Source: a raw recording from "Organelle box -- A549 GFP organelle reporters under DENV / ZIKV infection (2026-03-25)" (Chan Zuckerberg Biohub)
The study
Live A549 human lung adenocarcinoma cells, each well carrying one GFP-tagged organelle marker, were imaged in 3D every 6 h on a spinning-disk confocal in two uninfected wells, one Dengue-infected well and one Zika-infected well. The collection allows organelle appearance to be compared across these conditions.

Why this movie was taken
It is one field of uninfected control well B4, among 17 control fields with this marker (wells A4 and B4); fields of one well may overlap and are not independent replicates. Left, grey: GFP-tagged SLC3A2, a plasma membrane marker, as a maximum projection that may not span the cells' whole depth (gamma 0.7, fixed contrast; the brightest parts can saturate). Right, grey: label-free phase reconstructed from brightfield, one plane. There are only 4 frames, at 0, 6, 12 and 18 h after the first frame; 0.353 µm per pixel. Filming began a few hours after virus was added to the infected wells; this well is an uninfected control. Cells can move, divide or detach unseen between frames. Bleaching, drift and focus are not corrected. The field was not chosen for any event and may be uneventful.

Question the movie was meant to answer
Without virus, how do the SLC3A2 signal and the shape, number and arrangement of the cells compare across the four time points, as a baseline for the infected wells?

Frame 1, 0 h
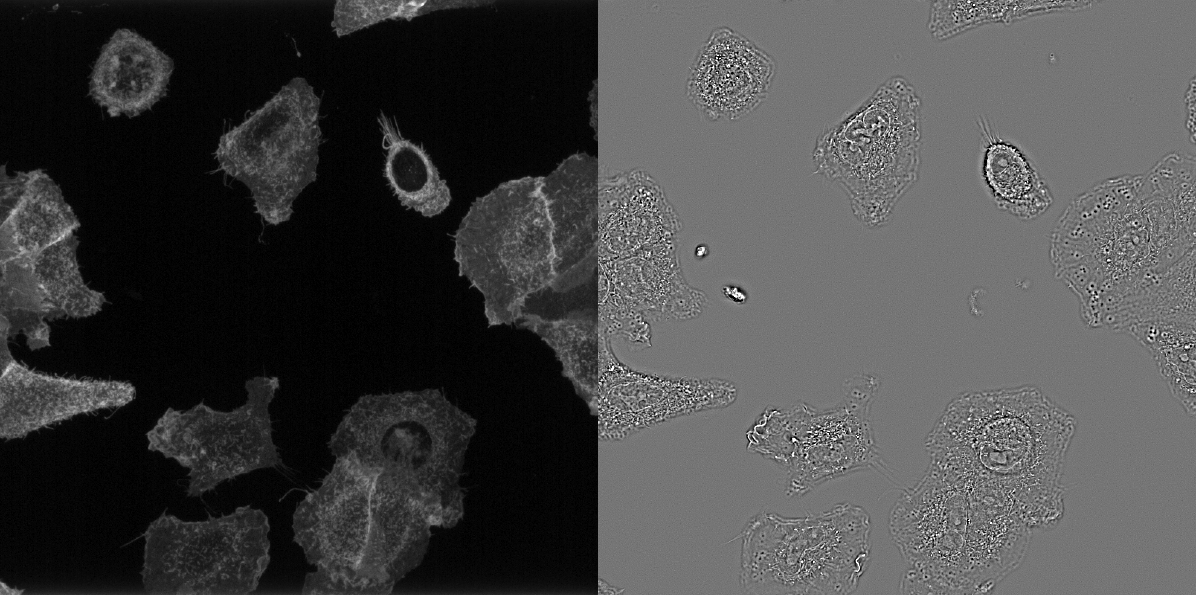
These are A549 cells, lung adenocarcinoma cells of alveolar epithelial origin that spread, crawl, divide and join into islands. SLC3A2 (CD98hc) is a single-pass membrane glycoprotein. From other work, it partners with light chains such as LAT1 and xCT, brings these amino acid transporters to the cell surface (PMC10562705), and supports β1-integrin signalling (PMC3879186). The GFP tag therefore outlines the plasma membrane, and this uninfected well shows how that membrane and the cell population behave over 18 h without virus.

At the start the culture is sparse: cells cover about a third of the field, as single cells and small islands separated by bare substrate. Most are well spread, with SLC3A2 over the surface, in short streaks and dots that are probably microvilli and small folds, and in fine spikes at the free edges. Neighbours meet along brighter lines, as expected where two membranes lie side by side or overlap. The isolated upper-middle cell shows no such line, yet in phase its nucleus already looks lobed or multiple.

One compact cell seems to have pulled in its margin, with a tuft of probable retraction fibres at one end; its thick edge is bright in phase contrast and SLC3A2. Its dark oval centre is probably the nuclear region, with the membrane above it outside the projected depth. It may be migrating, poorly spread or starting to round up. In the lower island, one cell holds a round, SLC3A2-poor area about 18 µm across that matches a round profile with nucleolus-like bodies in phase. This is probably a nucleus bulging beyond that depth; a vacuole or engulfed cell is less likely.

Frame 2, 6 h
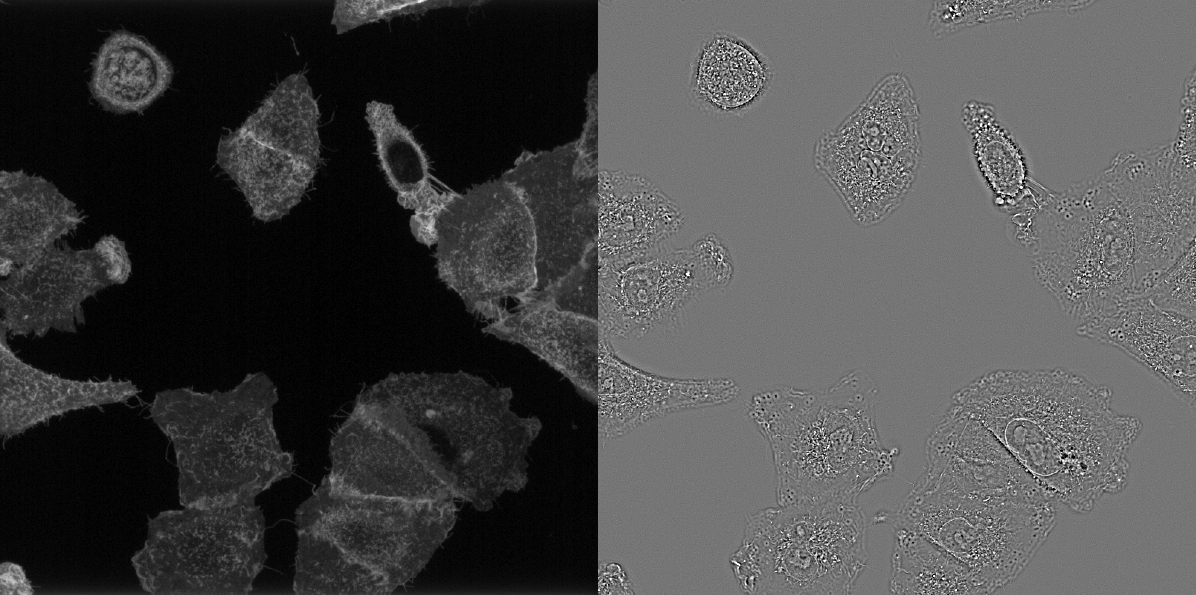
Over these 6 h the uninfected cells keep moving and spreading, and cover rises only from about 32% to 38% of the field. The isolated upper-left cell has become rounder at almost constant footprint (about 650 µm²), with a thicker phase edge and no nucleus that can be made out. It may be thickening before mitosis, but loose spreading could look the same.

The isolated cell in the upper middle keeps nearly the same footprint but now has an SLC3A2-bright line across it, passing between nuclear profiles. Two daughters' membranes meeting would give this. Its nucleus already looked lobed or multiple before the line appeared, however, so a dorsal fold across a multinucleate or lobed-nucleus cell fits as well, and a new division is not established.

Two formerly separate cells near the bottom have spread into contact. The compact cell has elongated rather than rounded up, which weakens the idea that it was entering mitosis. Its tuft is gone, and its other end, now folded or blebbed, is tethered to the neighbouring island by thin fibres; whether it is attaching or pulling away is unclear.

In the lower island, the round SLC3A2-poor area has become an oblique gap that still overlaps a nucleus in phase, supporting a bulging nucleus over a vacuole or engulfed cell. SLC3A2 remains at the surface and borders throughout.

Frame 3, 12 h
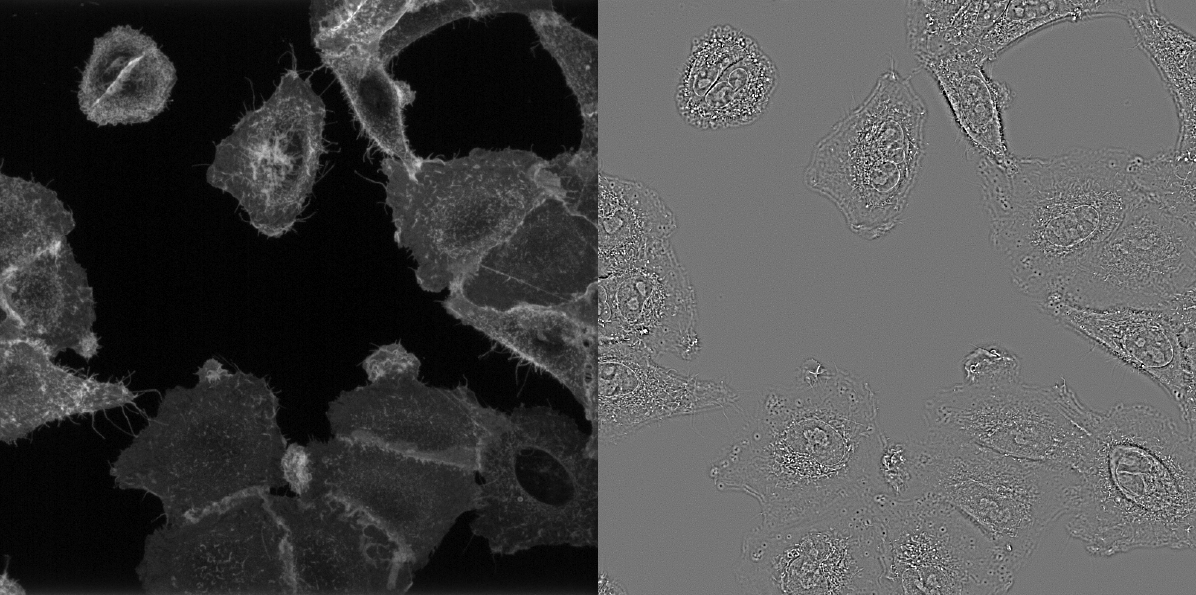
Between 6 and 12 h the uninfected cells join up further, their cover rising from about 38% to 52% of the field, and one has probably undergone mitosis. The upper-left cell, round and without an internal border at 6 h, now has a straight SLC3A2-rich line with nuclear profiles on both sides, matched by a boundary in phase, as expected where two daughters press together. It has also respread from about 650 to 960 µm². The bright line ends several micrometres short of the outline, so cytokinesis may be incomplete; mitosis itself was not captured.

A division of the upper-middle cell is now less likely: its line has given way to a central tangle of SLC3A2-rich ridges, while two nuclear profiles, or lobes of one nucleus, share an outline with no border between them. The ridges are probably dorsal folds; daughters sliding over each other cannot be excluded.

Cells have entered from the top, and an elongated cell, probably the former compact one, now bridges them to the right-hand island. The two lower groups have merged, with ruffle-like tufts at their free edges. The cell with the SLC3A2-poor oval has shifted outward but stays in contact; the oval now closely matches its nucleus in phase, again as expected for a nucleus bulging beyond the projected depth. SLC3A2 remains at surfaces and borders.

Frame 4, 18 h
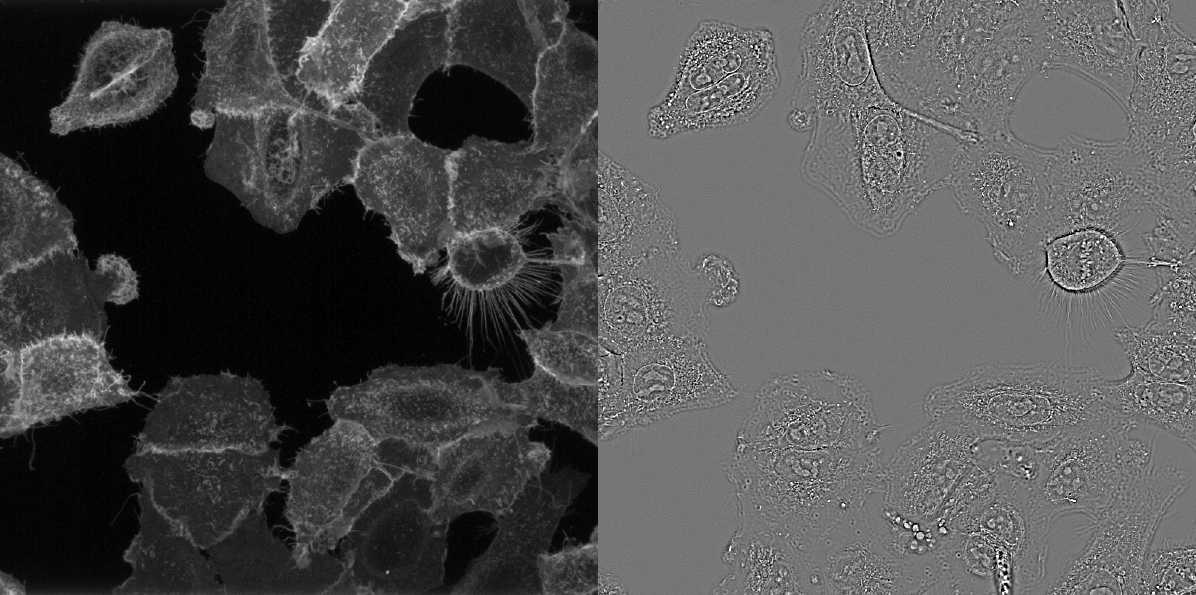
Uninfected cells are still cycling at 18 h, and one on the edge of the right-hand island is probably in metaphase. It has rounded into a thick body about 25 by 22 µm with a strong phase edge, and SLC3A2-positive retraction fibres, some more than 20 µm long, mark ground it once covered. A straight band of granules across its middle in phase is probably the metaphase plate, lying at right angles to the thickest fibre bundle; without a DNA label, detachment remains possible. The dark centre probably reflects its top rising beyond the projected depth.

In the lower left group, a cell with one nucleus at 12 h is now crossed by an SLC3A2-rich border with a nucleus close on either side, suggesting another division. A similar pair lies on the right-hand edge, where one elongated cell was seen before, but a neighbour entering could explain it. The upper-left pair has spread further, to about 1,260 µm², yet its bright line still stops short of the margin, so separation there is unconfirmed; a binucleate cell is possible.

The upper-middle cell has met a neighbour from the top and joined the right-hand island, whose cells now enclose a smaller bare patch, down from about 2,550 to 900 µm². Cells now cover about 64% of the field. Refractile granules in the lower group may be debris from a dying cell. Surface SLC3A2 varies between cells but persists, without an overall loss.

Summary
SLC3A2 is carried on the A549 plasma membrane, so its GFP tag shows how these cells spread, touch and fold their surface. In other work it brings amino acid transporters to the surface and supports β1-integrin signalling (PMC10562705, PMC3879186); this movie shows its location, not those functions. At 0 h single cells and small islands are separated by bare substrate, with SLC3A2 over the surface, in fine spikes and along contacts. By 6 h two lower cells have met, the upper-left cell has rounded, and a line crosses the upper-middle cell; that line is gone by 12 h and the nucleus looked lobed or multiple from the start, so a division there is not established. By 12 h cells have entered from the top, the lower groups have merged, and the upper-left cell has a septum-like line between nuclear profiles. By 18 h the upper-middle cell has joined the right-hand island, a lower-left cell has probably divided, and one rounded cell is probably in metaphase. Probable divisions, immigration, spreading and crawling together turn sparse cells into larger sheets around a shrinking bare patch.

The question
The movie answers partly. Without virus, SLC3A2 stays at surfaces and borders in all four frames. After undoing the display gamma, its mean level over the cells stays within about 10% of the starting value (slightly lower at 6 h, slightly higher at 18 h), so there is no overall loss; a projection separates surface from interior poorly. Cells cover about 32, 38, 52 and 64% of the field at 0, 6, 12 and 18 h, and cells in view, counting those cut by the edges, rise from roughly 20 to 30, through entry as well as probable division, so this is not a growth rate. Most stay spread; compact, elongated and rounded shapes also occur, and contacts increase most clearly at 12 and 18 h. Three other control fields, one from this well and two from the other, likewise gain cover (about 32 to 52%, 69 to 99% and 54 to 78%) without losing SLC3A2 signal between first and last frames; the second field of this well also has a contracted cell with long fibres. Rounding, bright folds and some debris are therefore not virus-specific by themselves. Starting density differs widely between fields, so infected wells need comparison across many fields.

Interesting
1. The upper-left cell's bright SLC3A2-rich line stops short of the margin at both 12 and 18 h, with nuclear profiles on both sides, while the whole pair spreads from about 960 to 1,260 µm². This could be tightly pressed daughters or failed cytokinesis leaving a binucleate cell; my confidence in either is low. Imaging every few minutes with DNA and midbody markers, or testing dye exchange after photoactivation, would decide.

2. The rounded cell at 18 h keeps long SLC3A2-positive fibres, mostly over open substrate, and its probable metaphase plate lies at right angles to the thickest bundle, so the spindle would point along it. In other cells, retraction fibres guide spindle positioning and respreading (PMC7614879). That they are retraction fibres is likely; a guiding role here is a guess from one cell. Spindle imaging on micropatterns, with laser cutting of the fibres, would test it.

3. SLC3A2-rich ruffled lobes appear at free edges of the left group at 6 and 18 h and the lower groups at 12 h. They might be macropinocytic ruffles, migrating fronts or blebs; confidence in any one is low. Fast actin imaging with fluorescent dextran uptake, with and without EIPA, would distinguish them.

